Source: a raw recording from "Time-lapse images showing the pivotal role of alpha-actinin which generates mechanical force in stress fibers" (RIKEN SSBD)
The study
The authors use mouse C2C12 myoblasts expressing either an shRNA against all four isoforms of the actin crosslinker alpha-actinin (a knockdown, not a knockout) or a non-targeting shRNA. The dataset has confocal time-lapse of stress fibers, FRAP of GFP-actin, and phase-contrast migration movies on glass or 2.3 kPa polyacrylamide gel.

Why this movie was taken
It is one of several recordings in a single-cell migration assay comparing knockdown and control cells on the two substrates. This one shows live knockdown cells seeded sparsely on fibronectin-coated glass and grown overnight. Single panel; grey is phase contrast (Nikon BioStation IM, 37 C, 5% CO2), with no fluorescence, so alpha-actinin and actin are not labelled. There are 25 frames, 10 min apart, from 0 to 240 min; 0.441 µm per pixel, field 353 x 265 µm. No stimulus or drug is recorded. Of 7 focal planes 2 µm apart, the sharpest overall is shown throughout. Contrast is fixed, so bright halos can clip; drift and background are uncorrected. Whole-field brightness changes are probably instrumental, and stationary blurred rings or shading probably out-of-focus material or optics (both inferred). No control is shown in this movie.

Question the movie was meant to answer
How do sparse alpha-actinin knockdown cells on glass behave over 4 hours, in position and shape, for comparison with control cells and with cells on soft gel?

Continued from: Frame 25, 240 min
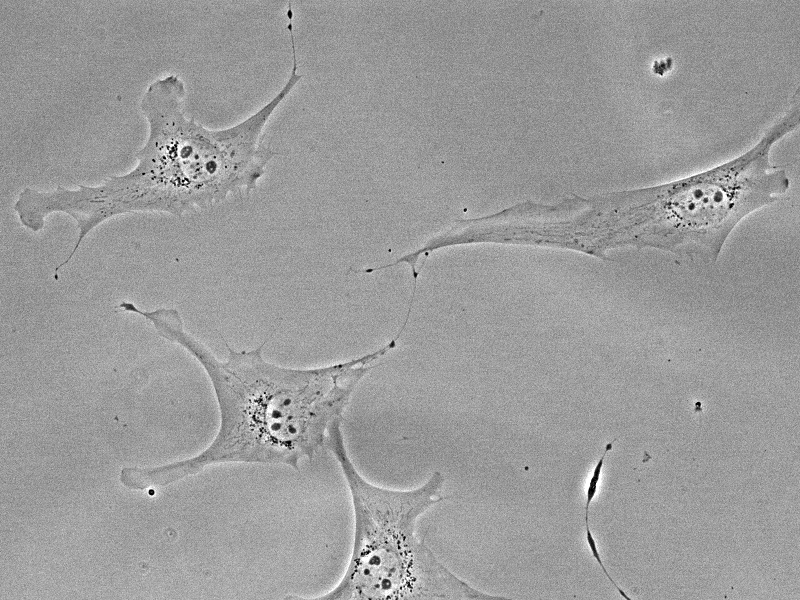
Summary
Each C2C12 myoblast crawls by pushing out actin-driven lamellipodia, gripping fibronectin and pulling the body forward by contraction. A cell moves when one front outcompetes its other anchored arms. From 0 to 50 min, the depleted cells raised and lost lobes within 10–20 min, while their nuclei made only small shifts. From 50–80 min the lower cell began polarising to the upper left. Its front repeatedly collapsed and regrew, and a rival left arm refilled from 140 min. The right-hand cell ran rightward from about 120 to 160 min, slowed by 180–210 min, then resumed. Its tail stayed anchored, so the body stretched. The upper-left cell built a leftward front from 140 min, and its nucleus followed steadily only after 210 min. Protrusion is therefore fast throughout, while body movement is slower and intermittent. Slow tail release and competing arms probably limit it. The small three-pronged body has no nucleus and is probably a cytoplasmic fragment; it lost its strand to the fifth cell at 90–100 min, straightened, and then mainly redistributed its cytoplasm.

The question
The movie answers this partly. Depleted cells on glass stay spread, multipolar and motile. Comparing 0 with 240 min, nuclei moved roughly 34 µm (upper-left), 35 µm (lower) and 51 µm (right-hand). Fixed specks barely shifted, so this is not stage drift. Most displacement came after 80 min. The 80, 130 and 160 min frames show changing arms, and 240 min shows the right-hand cell elongated with its tail still attached. The fifth cell is only partly visible here; in a recording of the overlapping field below, its nucleus moved about 48 µm. In two control recordings of the same assay, four nuclei moved about 3, 29, 41 and 52 µm, so the ranges overlap. With so few cells, some touching, and no soft-gel data, this movie cannot show whether knockdown alters speed, persistence or shape.

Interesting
1. Thin processes bead: the tether between the lower and right-hand cells (80–240 min), the upper-left cell's upper strand (from 140 min) and the anucleate fragment (repeatedly). Membrane tension may overcome weakened cortical or cytoskeletal support. The beading is clear and its cause uncertain. Control cells on glass also carry long beaded processes, so it is not specific to the knockdown. Compare bead frequency in many control, depleted and rescued cells, with membrane and actin markers and tension measurements.

2. Granules gather on the forward side of the nucleus in the lower cell (from about 90–100 min) and more weakly in the upper-left cell (from about 130–170 min, before its nucleus moves steadily). Organelles may reorient with polarity, before or after the nucleus moves. I am moderately sure of the pattern, less of its meaning. Label lysosomes, lipid droplets and centrosomes, and test whether their shift precedes movement.

3. The fifth cell stays in apparent contact with the lower cell from 60–70 min, and its nucleus later follows while the lower cell's front grows away. A ruffle on the lower cell's far flank at 50 min preceded contact, so contact did not start this polarity but could reinforce it or begin myoblast adhesion. Confidence is low, from one pair. Image cadherins and Rac activity, compare many contacting and isolated cells, and block cadherin.

